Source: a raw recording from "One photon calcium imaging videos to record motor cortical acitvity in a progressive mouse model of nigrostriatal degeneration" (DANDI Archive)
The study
MitoPark mice gradually lose nigrostriatal dopamine neurons. The authors imaged primary motor cortex (M1) in MitoPark and control mice repeatedly, at several ages, during a reach-to-grasp task, to ask how cortical activity and skilled movement relate to dopamine decline.

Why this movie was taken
It is one of many recordings in the collection, not selected for its content. It shows control mouse ncb1818 at the 20-week age point, freely moving. Virally delivered CaMKII-GCaMP6f in excitatory neurons (listed as layer 5 intratelencephalic) brightens as calcium rises. One-photon head-mounted microscope with prism GRIN lens, 20 Hz. Left: fluorescence with out-of-focus glow; any vessels look dark. Right: same field, local dF/F, -0.2% (black) to +3.0% (white); active neurons flash bright, but vessel edges can also show with motion or width changes. The clip is an excerpt, 0 to 59.45 s, 171 frames, each averaging 7 raw frames (about 0.35 s), so fast events are blurred. The right panel subtracts a 25 px blur, removing field-wide changes, and is zeroed at each pixel's 25th percentile. No motion or bleaching correction. Reach times and scale are not given; orientation may be rotated or mirrored.

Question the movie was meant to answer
Which places in the M1 field change in calcium signal over this minute, when, and how are the changes distributed in space and time?

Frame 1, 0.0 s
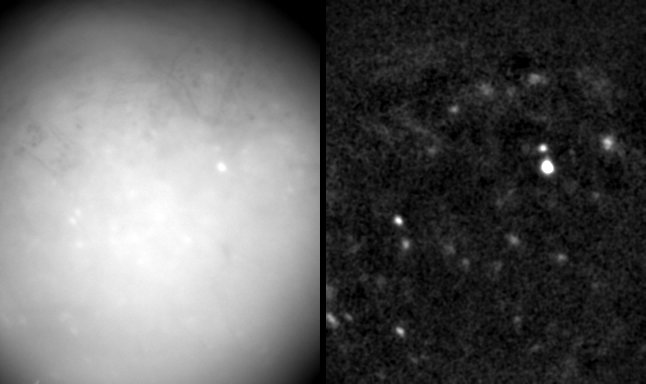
Excitatory neurons of primary motor cortex, listed as layer 5 intratelencephalic cells, are being filmed in a freely moving control mouse. From other work, these cells integrate thalamic and cortical input and project to other cortical areas and the striatum, helping to plan and shape skilled movements such as reaching; midbrain dopamine modulates this circuit. When a neuron fires, calcium enters through voltage-gated channels and binds GCaMP6f, which brightens within tens to hundreds of milliseconds and fades over several hundred more, so each frame reports recent spiking rather than single spikes. This animal supplies the reference with its dopamine neurons presumably intact, and the minute asks which cells become active, when, and whether together.

At the start, activity is already under way but sparse. One soma-sized spot is strongly above its own low level and also stands out in raw fluorescence, with a smaller active neighbour beside it. A second close pair and a few isolated cells elsewhere are moderately raised, and perhaps a dozen more are faint, some probably deeper and blurred by scatter. Most of the field is near baseline, its broad glow coming probably from out-of-focus cells and neuropil. Fine dark vessels cross one margin. No reach can be inferred from this frame.

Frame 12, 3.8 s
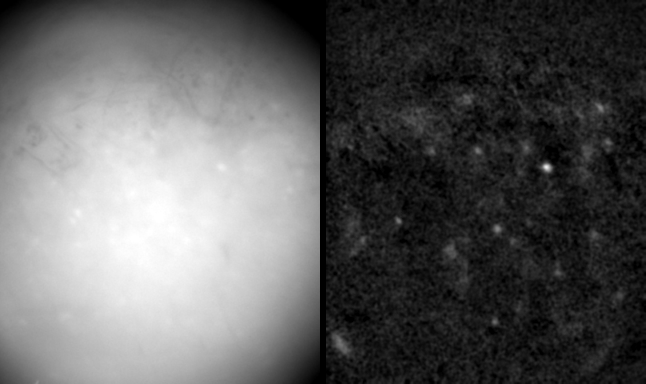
The neurons active at the start mostly wind down, each at its own pace, and no population-wide burst replaces them. The brightest cell shrinks toward a modest spot by 3.8 s and dims in raw fluorescence too. Its small neighbour is nearly gone by 1.4 s, which supports two separate cells rather than one cell and its halo. In the second pair, one cell fades within about a second while the other lingers faintly; the isolated cell nearby is also almost gone by 1.4 s. A cell toward one side is an exception: it falls to under a third of its starting signal by 2.1 s, then flares again at 2.4 to 3.1 s, so it probably fires a second burst.

A decline over several seconds outlasts GCaMP6f's usual decay after brief firing. The brightest cell is therefore probably still spiking at a falling rate, or slowly clearing a large calcium load; the frames cannot separate these.

A few other cells rise weakly by 3.8 s, scattered through the field. An elongated patch near one margin has been present since about 2.4 s, perhaps a blurred cell or process, though motion is possible.

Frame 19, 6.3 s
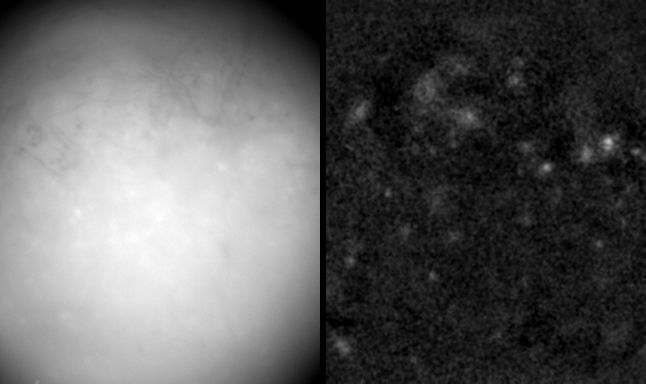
Activity passes from one small set of neurons to another, with the newer signals mostly in the vessel-crossed half of the field. The cell brightest at 3.8 s keeps fading slowly but is still raised at 6.3 s, while a close neighbour rises and peaks near 4.9 s, then largely fades. Another isolated cell peaks around 4.5 to 4.9 s and is nearly gone by 6.3 s. A cluster near one side strengthens from 4.9 s and still contains the strongest cell at 6.3 s. These staggered time courses suggest different cells fire in turn, though whether they share an input or relate to movement is unknown.

Broader, softer patches also come and go, probably deeper cells or neuropil blurred by scatter. At 5.6 s fine streaks follow the vessels, so brain motion or vessel-width change probably contributes there; the compact spots that persist across frames are better evidence for calcium.

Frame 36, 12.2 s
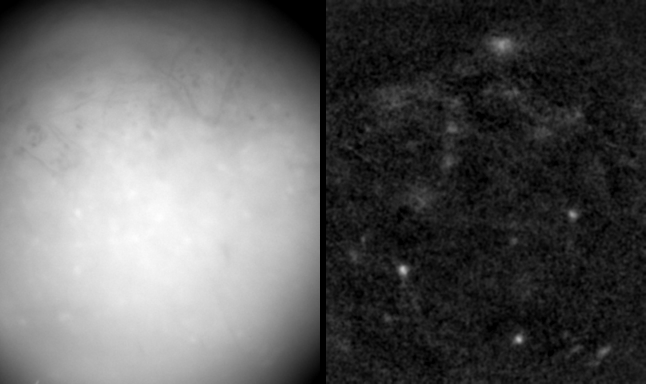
A group of neurons becomes active within about a second, the first such shared rise in this clip, and the field then goes quiet before a different small set fires. At 7.0 to 7.3 s the side cluster's strongest cell brightens further while roughly a dozen compact cells light up, many in the half away from the vessels that had been almost silent. One is bright enough to show in raw fluorescence. Most fade over the next one to two seconds, as expected once firing stops, but one central cell declines over about five seconds, so it probably keeps spiking. Shared input or a movement could recruit these cells together, but with so many cells turning over independently the coincidence could also be chance; behaviour is not visible.

Two soft patches, probably deeper cells or neuropil, outlast the episode until about 10.1 s. Around 10 to 11 s few cells remain raised. By 12.2 s three compact, widely separated cells stand out, one of which peaked at 11.5 s and is already past its maximum, along with a new blurred source near the vessel-side margin. So far one brief group rise stands against otherwise sparse firing.

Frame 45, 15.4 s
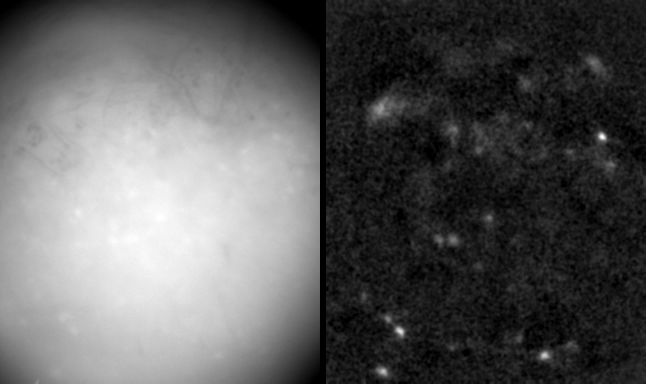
The population turns over again, neuron by neuron, without repeating the group rise near 7.3 s. Two of the three cells active at 12.2 s peak at 12.6 s and lose at least half their signal by 13.3 s, slightly slower than or close to GCaMP6f decay once spiking stops (half-decay about 0.35 s with wide spread for viral expression, PMC4177405). The third, past its peak since 11.5 s, dims to 13.0 s and then recovers to about 14.0 s, so it probably fires again.

New cells then join in sequence. A cell at the margin away from the vessels is faint at 13.3 s, climbs to a peak near 14.7 s and is still bright at the end, probably with repeated spiking. A cell on one side appears by 13.7 s, steps up again and peaks near 15.0 s. A central cell rises at 14.3 s and has dimmed by 15.4 s, when its neighbour and several other compact cells are active.

Near the vessels, soft patches replace one another over seconds, probably blurred deeper cells or neuropil. Fine relief-like texture at 12.6 s coincides with a brief sideways shift of the field, so I would not read it as calcium; whether it links to the turnover is unknown.

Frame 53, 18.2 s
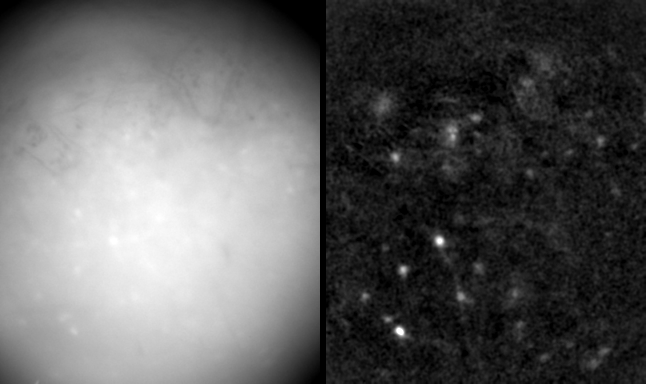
Activity moves in two steps: first to neurons near the vessels, then to cells in the middle and far half of the field. Several near-vessel cells flicker on together at 15.7 s. One of them brightens strongly by 16.4 s, and a second joins it and peaks around 16.8 to 17.1 s, as does a cell in the far half. All three fall sharply by 17.8 s, consistent with short bursts and GCaMP6f decay.

By 17.8 s, one member of the central pair, faint at 15.4 s, fires strongly enough to brighten the raw image. A far-half cell that had peaked at 12.6 s and gone silent flares again at the same moment, and another far-half cell, bright at 15.4 s, dims and then flares too, so the same neurons are reused within seconds. The margin cell that had stayed bright fades by 16.4 s.

At 18.2 s a thin line runs from the central cell to another spot, perhaps a dendrite or axon. Relief-like texture near the vessels suggests motion, so that link is uncertain.

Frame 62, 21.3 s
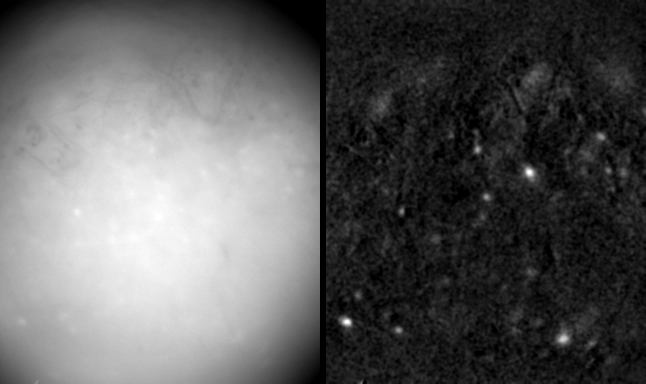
Activity keeps passing from one small group of neurons to the next, mostly among cells that have fired before. The central cell dims steadily from 18.2 s and is almost gone by 20.3 s. Its neighbour, faint at 18.2 s, fires strongly by 18.9 s and has faded by 20.3 s, while a cell at the side margin shows a similar brief rise. A different cell, in mid-field toward one side, steps up between 18.2 and 18.9 s and then simply holds, in raw fluorescence too; such a step and plateau suggests steady firing or lastingly raised calcium rather than a burst. The far-half cell that flared earlier stays bright until 20.3 s and then weakens, so it probably spikes repeatedly.

The side cell that peaked near 15 s fires again, peaking around 20.0 s. Another far-half cell is building by then. By 21.3 s the neuron that led near the vessels at 16.4 s, on the edge of mid-field, has risen sharply again, and a second margin cell is bright.

The thin line seen at 18.2 s is gone by 18.9 s, when a fainter streak leaves the central cell in another direction; a neurite remains unproven. A soft near-vessel patch peaks around 19.2 to 19.6 s, probably blurred activity, but the later dark vessel edges suggest motion or vessel-width change.

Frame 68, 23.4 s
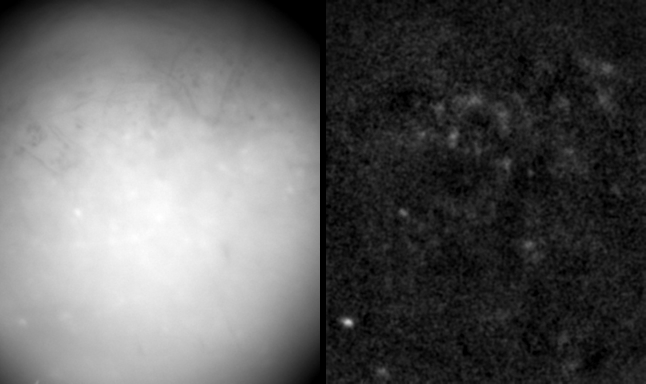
Compact-cell firing winds down across most of the field, leaving one margin neuron as the main sustained source. The mid-field cell stays bright through 21.7 s and fades over the next second or so, while a neighbour nearer the vessels peaks at 21.7 s and declines more gradually. Several cells toward one side also weaken by 22.7 s. The far-half cell that was building earlier holds until 22.0 s, then drops sharply at 22.4 s, consistent with spiking stopping and GCaMP6f decaying. The margin cell remains bright to 23.4 s, so it probably keeps firing.

As these cells fade, broader patches brighten in mid-field, strongest around 22.4 s, probably from deeper cells or neuropil. One lingers to 23.4 s, when weak patches form a partial ring in the near-vessel half. The ring may be several blurred sources around a dimmer region, with motion or vessel-width change possibly contributing; its shape does not establish a spreading wave.

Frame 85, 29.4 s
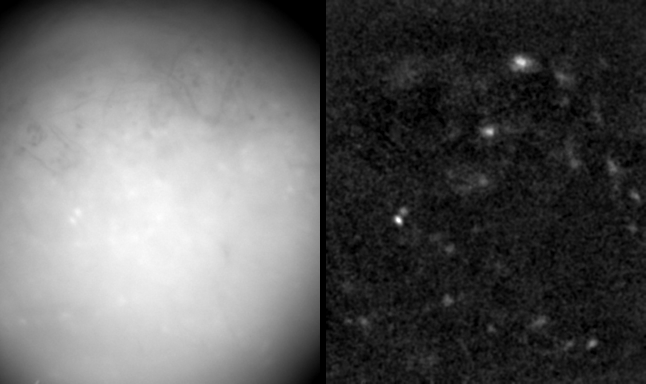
Firing spreads back out from one dominant margin neuron to many neurons taking turns, with no shared burst like the one at 7.3 s. The margin cell weakens by 24.5 s and is only faint by 26.6 s, so its sustained firing has probably ended. Meanwhile a compact near-vessel cell and a softer mid-field source are bright at 24.5 s and nearly gone a second later, consistent with brief spiking.

Two adjacent far-half neurons exchange dominance: one leads at 25.5 s, both are moderate at 26.6 s, and the other is stronger at 28.3 s. Neighbours are therefore not locked together. A cell near the vessel margin stays raised from 25.5 s and brightens again at 29.4 s, probably through renewed firing. By then another near-vessel cell has newly appeared, and one of a close side pair is bright enough to show in raw fluorescence.

The partial ring has broken up by 24.5 s without travelling outward, favouring separate blurred sources over a wave. Streaks near the vessels at 27.3 s probably reflect motion.

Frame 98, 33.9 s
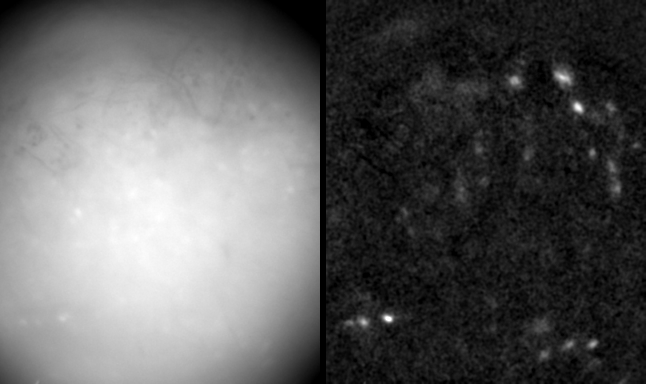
Two small groups of neurons fire in turn, separated by a lull around 32.5 s, still without the broad recruitment seen at 7.3 s. The strong cell of the side pair drops by 30.1 s, matching GCaMP6f decay after a brief burst, whereas the near-vessel margin cell fades over about three seconds, so its firing probably tapers off.

By 30.8 s a mid-field cell and two cells on the opposite side from the pair have risen; one of those two is stronger at 31.5 s and largely gone a second later. A new near-vessel cell then builds from 32.5 to 33.9 s. Its neighbour and a far-half cell are faint at 33.2 s but bright at 33.9 s, the latter also in raw fluorescence. Their near-coincidence across the field could reflect shared input or chance.

A soft band appears in mid-field at 30.8 s, and another nearer the vessels at 33.2 s. Scattered spots separate them, so blurred deeper cells or neuropil activated successively are likelier than a travelling wave.

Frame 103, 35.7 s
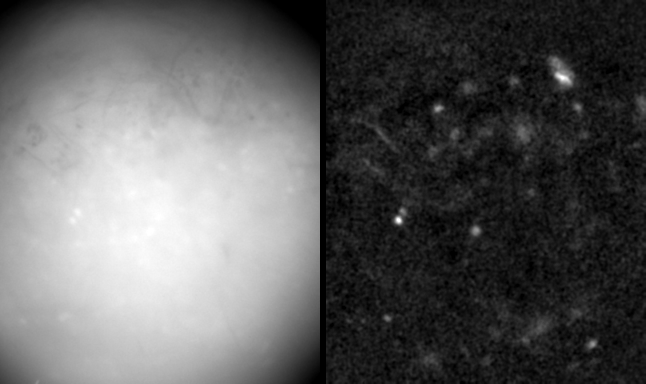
Firing moves from the group active at 33.9 s to a few neurons in mid-field, while one near-vessel source stays active. The bright far-half cell holds to 34.3 s and then declines stepwise to a faint spot by 35.7 s. One near-vessel neighbour falls over the same period and at nearly the same rate, so firing probably tapers or stops in both as calcium is cleared.

As they fade, a close side pair and a central cell rise together at 34.6 s. One member of the pair, the cell that flared at 29.4 s, is strongest by 35.0 to 35.3 s and stands out in raw fluorescence. Its partner is also bright there but changes little: it has stayed near the raised level it stepped up to at 18.9 s, which suggests steady firing or lastingly high calcium rather than resting fluorescence alone.

The persistent near-vessel source gains a second lobe from 35.0 s, probably an adjacent cell or a dendrite. A soft source nearby peaks at 35.3 s, and a separate compact cell appears at 35.7 s. Thin lines following vessels from 34.6 s more likely reflect motion or vessel-width change than active neurites.

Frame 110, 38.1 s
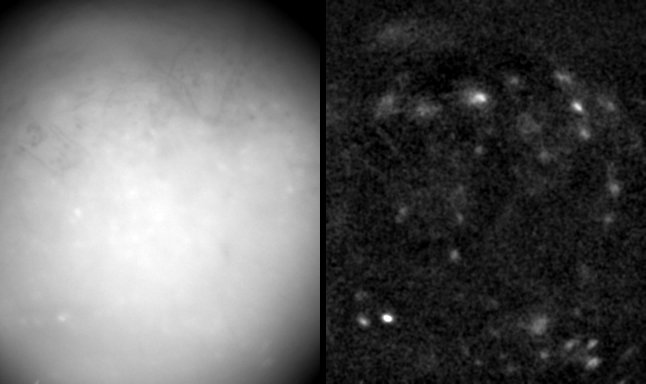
Firing leaves the mid-field neurons and builds in two far-half groups and a set of near-vessel cells. The strong member of the side pair holds to 36.4 s, then drops sharply by 37.1 s and also fades in raw fluorescence. The central cell is gone by then too, consistent with spiking stopping and GCaMP6f decaying.

Two neighbouring far-half neurons start separately: one leads at 36.4 s, while the other, faint until then, dominates from 37.1 s and stands out in raw fluorescence, probably with sustained spiking. This second cell rose together with a near-vessel neuron around 33.9 s, and that near-vessel neuron climbs again now, from 36.4 s. Two joint episodes in cells far apart make shared input more plausible. In the other far-half group, a cell raised since about 32.5 s is joined by a neighbour by 36.8 s and another by 37.8 s, perhaps through shared local input.

The persistent near-vessel source fades as this compact neighbour strengthens. Soft patches near the vessels emerge from 37.4 s, and one gains a bright core at 38.1 s, probably a cell beginning to fire strongly. Vessel-aligned streaks come and go, favouring motion or vessel-width change.

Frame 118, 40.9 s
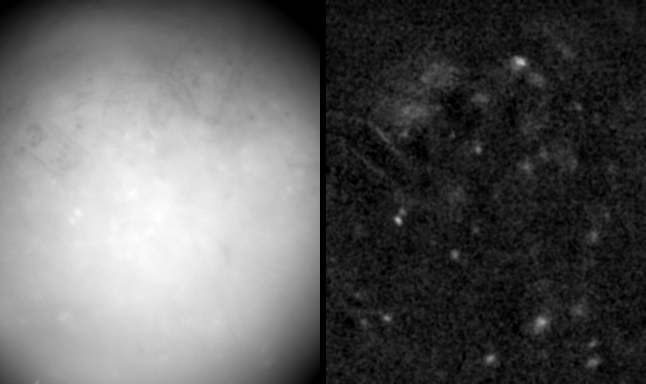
Firing passes from the groups active at 38.1 s to a short relay of single neurons, again without broad recruitment. The near-vessel cell with the bright core holds to 38.5 s and then fades into a soft patch. The dominant far-half neuron declines over nearly three seconds and dims in raw fluorescence, so its firing probably tapers off.

One member of the side pair flares by 39.2 s, also in raw fluorescence, and fades by 40.6 s. It is probably the cell that fired near 35 s, reused after a few quiet seconds. Two cells between the vessels and mid-field follow, one peaking at 39.5 s and the other at 39.9 s. A near-vessel neuron builds gradually from 39.5 to 40.9 s, a soft far-half source stays active, and a new far-half cell appears at 40.9 s.

Parallel streaks along vessels, strongest at 39.5 to 39.9 s, suggest motion or vessel-width change, so the diffuse mid-field patch then is weak evidence for calcium.

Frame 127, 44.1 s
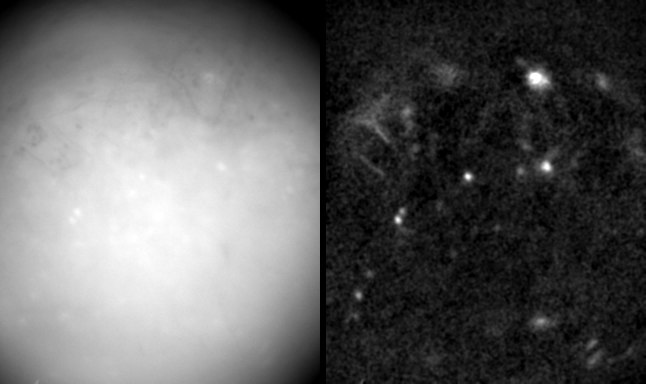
Firing passes between two adjacent near-vessel neurons, then spreads to separate mid-field cells. The cell that had been building at 40.9 s leads until about 41.6 s, then fades as its faint neighbour overtakes it by 42.0 s. That neighbour becomes the strongest source and brightens the raw image by 44.1 s. A rise over two to three seconds outlasts GCaMP6f's response to one brief burst, so calcium is probably accumulating through repeated spiking.

A central cell appears at 43.0 s and strengthens to 44.1 s. Several mid-field spots emerge at 43.4 s, but only one becomes strong by 44.1 s, also in raw fluorescence. It lies where the brightest cell at 0 s was, so that neuron is probably firing again after more than half a minute near baseline. The side pair is active again at 41.3 s, dips, and returns from 43.0 s, suggesting intermittent firing. In the far half, one cell fades by 42.0 s while the soft source persists.

Relief-like texture at 43.0 s suggests brief motion, but the compact cells outlast it, favouring calcium.

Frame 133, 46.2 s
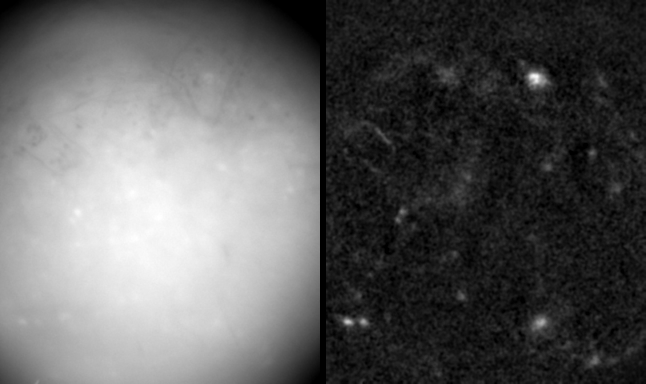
Firing drains out of the mid-field neurons while two adjacent cells in the far half switch on together. The central cell and its brighter mid-field neighbour dim steadily from 44.1 s and are only faint by 45.8 s, a graded decline that suggests spiking has tapered off or stopped as calcium clears. The stronger member of the side pair holds to 44.8 s, then falls too. In contrast, the dominant near-vessel neuron weakens only slowly and is still the strongest source at 46.2 s, so it probably keeps spiking.

The far-half pair, near the side margin, is not evident at 44.8 s but both cells are bright from 45.1 to 46.2 s. Neither is new: one is at the position of the margin neuron that fired through 21 to 25 s, and the other was active near 33.9 and 36.4 s. Their joint onset now could reflect shared input. The soft far-half source dips around 44.8 s and recovers, probably through renewed firing. A soft near-vessel patch peaks around 44.4 to 44.8 s and fades, while a faint haze around the central cell at 45.8 to 46.2 s may be blurred neuropil.

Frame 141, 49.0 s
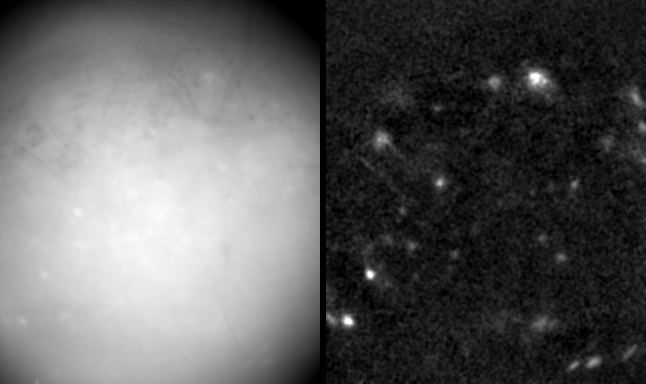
Sparse firing gives way to a near-simultaneous recruitment of separate neurons, involving at least as many cells as the group rise near 7.3 s. The far-half pair weakens from 46.5 s and is dim by 47.6 s, while a few mid-field cells rise modestly in turn and a source near the far margin strengthens to 47.6 s. Then, between 47.9 and 49.0 s, a near-vessel cell, a mid-field cell and a far-half side neuron brighten, the last also in raw fluorescence. Fainter cells and a group at the opposite margin join them. Shared input is plausible, but independent turnover could sometimes line up this many cells.

One member of the far-half pair also flares again while its partner stays quiet, so their earlier joint onset did not mean fixed coupling. The dominant near-vessel neuron stays bright throughout and a neighbour joins by 49.0 s, consistent with continued spiking, whereas the soft far-half source fades.

Elongated spots at the far margin may be neurons stretched by edge optics or motion. Lines along vessels up to 47.9 s remain weak evidence for calcium.

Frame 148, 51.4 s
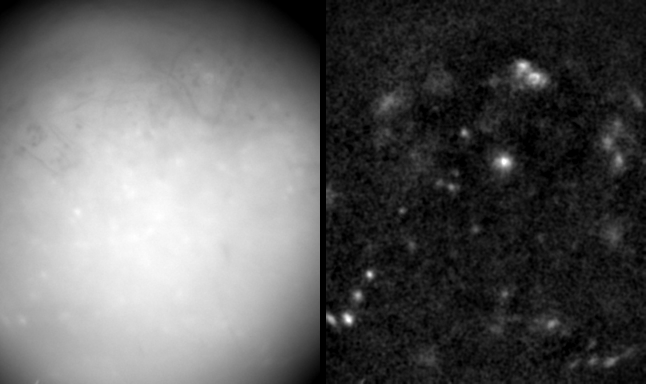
The near-simultaneous recruitment breaks up cell by cell, and firing shifts to a central neuron and to close neighbours of cells already active. The mid-field cell that joined the episode fades first. The near-vessel cell peaks at 49.3 s and declines over about two seconds, and the far-half side neuron weakens only partly, both more slowly than GCaMP6f's decay after a short burst, so their firing probably tapers.

The central neuron, silent at 49.0 s, climbs from 49.3 s to become one of the brightest cells by 51.4 s, also faintly in raw fluorescence. This ramp suggests calcium accumulating through repeated spiking. Beside the dominant near-vessel neuron, the adjacent cell that led at 40.9 s emerges by 49.7 s and draws level around 50.8 to 51.1 s, after which both dim together. They overlap here rather than handing over. The declining far-half side neuron likewise gains an active neighbour, while another far-half cell peaks around 50.4 to 50.7 s and fades.

Soft side-margin sources return from 50.7 s, probably blurred cells or neuropil. Streaks at 49.3 to 49.7 s suggest motion.

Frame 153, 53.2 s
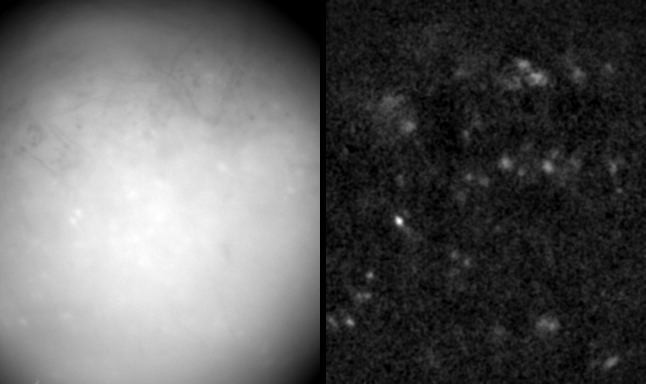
Calcium drains from the neurons that led at 51.4 s, and firing restarts in a side-pair cell and then in several separate cells. The central neuron fades gradually over nearly two seconds, so its spiking probably tapers. The adjacent near-vessel neurons also weaken but stay active. The far-half side group dims too, although one member gains an active neighbour around 52.1 to 52.5 s.

A cell beside the central neuron brightens briefly at 52.1 to 52.8 s. The side-pair cell then jumps at 52.8 s and is the strongest source at 53.2 s, standing out in raw fluorescence next to its steadier partner. It is probably the cell that fired near 35 and 39 s, so the same neuron is reused after quiet intervals. At 53.2 s another mid-field cell switches on, also in raw fluorescence, with weaker sources around it and near the vessels; shared input is possible but unproven.

A soft band beside the near-vessel pair, clearest at 52.1 s, fades without travelling, probably blurred neuropil or motion.

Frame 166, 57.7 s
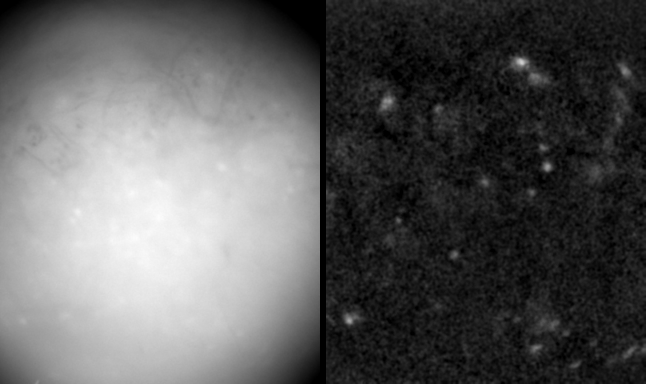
A mid-field neuron takes over as the dominant source, while the group around it flickers and then quiets. The cell that switched on at 53.2 s climbs steeply by 53.9 s, keeps brightening in raw fluorescence to about 54.9 s, and then fades over roughly three seconds. A climb of about two seconds suggests repeated spiking that then tapers as calcium clears. It lies where the brightest cell was at 0 s and where a mid-field cell fired at 44.1 s, so one neuron has probably dominated in separate bouts.

The side-pair cell dims at 53.9 s as cells just beside it brighten, flares again at 55.3 s and is nearly gone by 57.7 s. Nearby neurons thus fire on overlapping but separate schedules.

By 57.0 s few cells remain strong. At 57.7 s one of the near-vessel neighbours and a far-half side neuron brighten again, while a compact source appears within a soft near-vessel patch, probably a cell beginning to fire.

Relief-like texture from 53.9 to 54.6 s accompanies a small shift of the field, weakening the broad near-vessel band, and the many faint spots seen then, as calcium evidence. The elongated side-margin streak at 57.0 to 57.7 s is likewise ambiguous.

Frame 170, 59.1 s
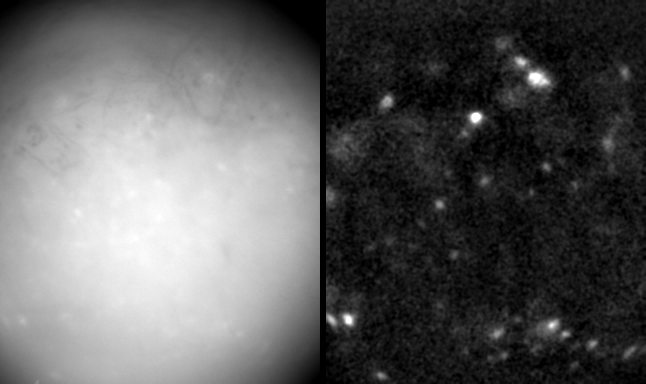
Firing builds again in separate neurons near the vessels and in the far half as the clip nears its end. In the near-vessel pair, the cell leading at 57.7 s stays active while its neighbour strengthens from 58.1 s and overtakes it by 58.4 s. The order is the one seen at 41 to 42 s and the reverse of that near 50 s, but the first cell fades little, so this is overlap more than a handover. Between the vessels and mid-field, a neuron with no clear signal at 58.1 s appears at 58.4 s and becomes one of the brightest sources by 58.8 s, also in raw fluorescence. It lies where a near-vessel cell peaked at 16.8 s, so it is probably that cell again. Such a steep, sustained rise suggests a burst of spikes loading the soma with calcium.

In the far half, several cells rise from 58.1 to 58.4 s, whereas the side neuron dips and then flares with its margin neighbour by 59.1 s. These staggered onsets fit partly shared input but not one synchronous volley. The compact source in the soft near-vessel patch persists, supporting a cell, and dims slightly by 59.1 s. The side-pair cell keeps fading.

